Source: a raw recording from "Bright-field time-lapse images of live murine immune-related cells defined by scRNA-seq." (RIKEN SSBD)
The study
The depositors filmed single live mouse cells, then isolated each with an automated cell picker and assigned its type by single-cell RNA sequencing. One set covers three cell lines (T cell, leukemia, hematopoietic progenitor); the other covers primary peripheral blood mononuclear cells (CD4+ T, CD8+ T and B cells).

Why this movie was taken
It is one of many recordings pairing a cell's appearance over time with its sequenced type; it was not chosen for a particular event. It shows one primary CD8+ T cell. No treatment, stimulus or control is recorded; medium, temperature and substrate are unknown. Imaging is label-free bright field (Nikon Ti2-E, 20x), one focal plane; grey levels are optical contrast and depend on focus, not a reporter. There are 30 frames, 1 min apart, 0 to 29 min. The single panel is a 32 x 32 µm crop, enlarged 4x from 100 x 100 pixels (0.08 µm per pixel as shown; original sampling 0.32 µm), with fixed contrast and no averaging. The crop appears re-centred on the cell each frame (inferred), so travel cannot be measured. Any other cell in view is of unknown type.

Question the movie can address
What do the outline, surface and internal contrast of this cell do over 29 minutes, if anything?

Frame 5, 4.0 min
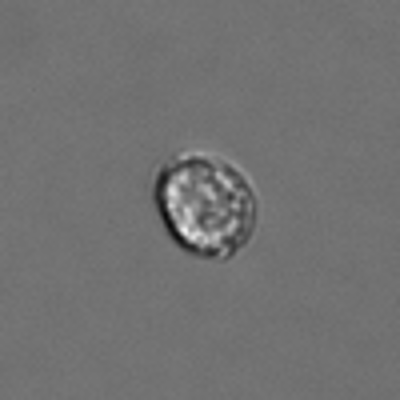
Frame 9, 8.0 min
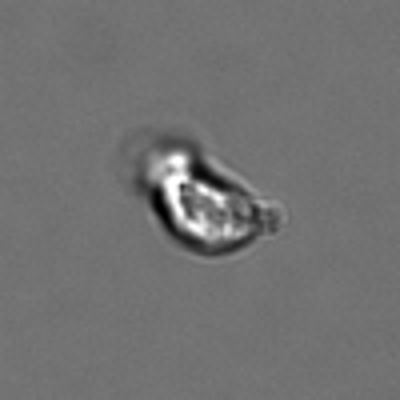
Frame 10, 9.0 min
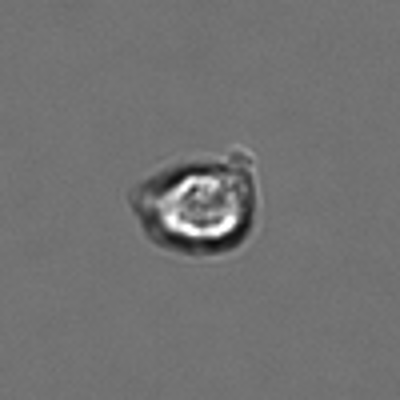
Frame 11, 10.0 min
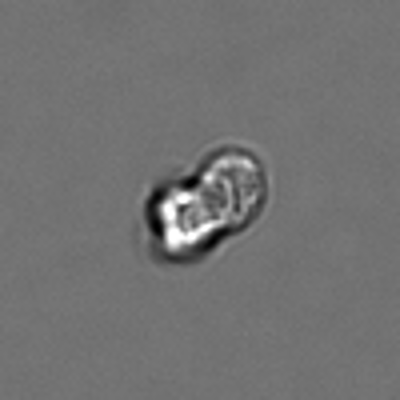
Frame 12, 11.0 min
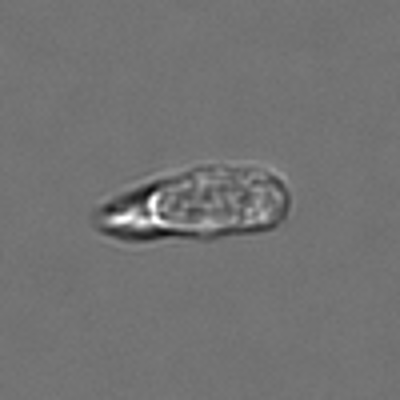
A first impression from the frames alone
Pauses fall in flat, low-contrast states; strongly refractile states go with movement. The near-stationary time points (4, 7, 12, 17 and 25 min) all show a sharp, low-contrast cell. The most refractile, blurred shapes (8-10, 13, 20, 27 and 29 min) all fall in minutes with roughly 3-15 µm displacement. The relation is one-way, since some flat frames (15, 22, 26 min) also move. A cell crawling by adhesion would be expected to travel when spread and stop when rounded up. The opposite trend suggests that close contact brakes this cell and that it travels poorly attached, by weak-contact amoeboid motion or swimming. Naive human T cells are known to do both (PMC10562802). Passive transport of a lifted cell is the main rival.

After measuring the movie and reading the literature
T cell travel follows elongation, not optical brightness
When we recovered how far one mouse CD8+ T cell moved each minute, the distance went with how stretched the cell was and showed no significant link to how bright or blurred it looked, so the idea that close contact with the dish stops it is not supported, although contact itself was never imaged.

First, what could not be tested: contact with the dish was never imaged, the uncropped field is not available, and no debris served as a flow marker. Any statement about attachment is therefore inference.

The first reader proposed that this T cell pauses when flat and low in contrast and travels when refractile, implying that contact brakes it. The crop follows the cell, but a fixed background texture allows real displacements to be recovered: one clear solution per step, and two-minute shifts equal the summed steps in 28 of 28 cases. The cell is motile, with a 130 um path and steps up to 14.8 um/min, against about 0.9 for two quiet cells. Cropping and enlargement cannot produce such steps; the single focal plane can, however, produce contrast changes, and one-minute sampling hides motion within steps.

The pauses are real: five steps of 0.2-1.1 um. Frames ending them are somewhat flat (nominal p 0.024), frames beginning them are not (p 0.33), and two of the reader's five times appear to be frame numbers. The six most refractile frames all follow steps of at least 2.8 um, but average 4.46 against 4.48 um for the rest. Contrast has no significant relation to step size (rho 0.24; 0.01 for two-minute steps), though 29 steps cannot exclude a weak one. The same test detects elongation (0.56) and area (0.63), and still does when only the thick cell body is tracked (0.55, 0.60). Against this, shape does not predict the following step, and elongation falls to 0.36 (p 0.09) without the fastest run.

The best reading for this cell is ordinary amoeboid stop-and-go movement. Its tip trails the coming step in 14 of 19 elongated frames, consistent with a uropod (inference). That is not general: in plate3_36 the tip mostly leads. Elongation-movement coupling holds in 2 of 3 shape-changing movers. The contrast relation appears in 1 of 5 other movies, plate3_36, where it is robust; this counts for the reader, and its cause is untested. Passive transport during the fast run is not excluded: steps decay after 19 min and a round cell in plate2_22 seems to drift. The turning path and trailing tip argue against it.

The nearest paper opened, PMC10562802, reports fast human naive T cells as adherent (14.2 um/min) and slower ones as swimming (6.2), the reverse of the reader's inference. Elongation with travel is known in other crawling cells. The record has no motility analysis and no paper was found. What remains is a real stop-and-go pattern, an unconfirmed contrast rule and an unsupported adhesion reading.

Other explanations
1. Reader's reading: flat = close contact that brakes; refractile = poorly attached and moving. About 7%. For: frames ending the slowest steps are somewhat flat (nominal p 0.024); plate3_36 has a robust positive contrast-movement relation. Against: main correlation not significant (2-min 0.01); refractile frames move no more than others; long steps go with larger projected area; PMC10562802 reports fast = adherent. Bright-field contrast does not show contact.
2. Passive transport of a lifted cell, for the fastest segment. About 13%. For: steps fall 14.8, 10.1, 5.8, 5.2, 4.6, 0.8 um after 19 min; a round cell in plate2_22 travels smoothly (net 183 of 190 um); a speck at 18 min appears in one frame only. Against: about 90-degree turn, tip trailing along it; two plate8 cells stay put, though simultaneity is unknown.
3. Displacement an artefact of crop, registration or stage. About 3%: closure is exact and steps of 5-15 um far exceed the 0.9 um floor.
4. Real but weak contrast-movement coupling without detachment (thick or raised lobes during deformation). About 20% as a correlation, overlapping the others: partial rho 0.34, p 0.07 in main; present in plate3_36.

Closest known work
NEAREST: PMC10562802 (opened, passages): human naive T cells on ICAM-1 alternate adherent crawling (14.2 um/min) with non-adherent swimming (6.2 um/min), by IRM. Same: intermittent speed in this range. Differs: human, chemokine, contact measured, and fast means adherent, the reverse of the reader's inference. Left as new: only a weak, unreplicated flat-frame tendency at the end of pauses.
PMC2581918 (opened, passages): Dictyostelium, round/slow vs elongated/fast. Same: elongation goes with travel. Differs: amoeba; compares states.
PMC5980085 (opened, passages): fibroblasts crawl along their long axis; velocity follows rate of shape change. Differs: slow adherent cells.
PMC11520405 (abstract only): migrating immune cells in label-free movies unavoidably go out of focus; supports focus as a source of contrast.
PMC3212573 (abstract only): amoeboid cells walk, glide and swim with the same pseudopods.

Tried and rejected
- Contrast vs step at lags -1, in, out, +1, and mean, max, min of adjacent steps, three contrast measures: none significant in main. One rim measure at the lowest threshold gave -0.41, p 0.026, lost at higher thresholds.
- Absolute contrast change vs step: 0.31, p 0.10.
- Contrast explained by area or elongation in main: no (about 0 to -0.17).
- Elongation result as a centroid artefact of protrusions: rejected for main by body-centre tracking.
- Trailing tip as a general rule: rejected; trails in main (14/19) and plate8_91 (18/25) for the coming step, but leads in plate3_36 (8/12).
- Common flow or stage motion across plate8 movies: |r| up to 0.29, and -0.55 on one axis for main vs plate8_91, opposite in sign to a shared shift; simultaneity unknown.
- Debris as flow marker: one speck in one frame; unusable.
- High-gain view saturated.
- plate8_91 jumps are large; 12 of 13 testable lag-2 closures passed, so its steps are less certain.
- Many correlations were run without correction; nominal p values near 0.02-0.1 should not be leaned on.

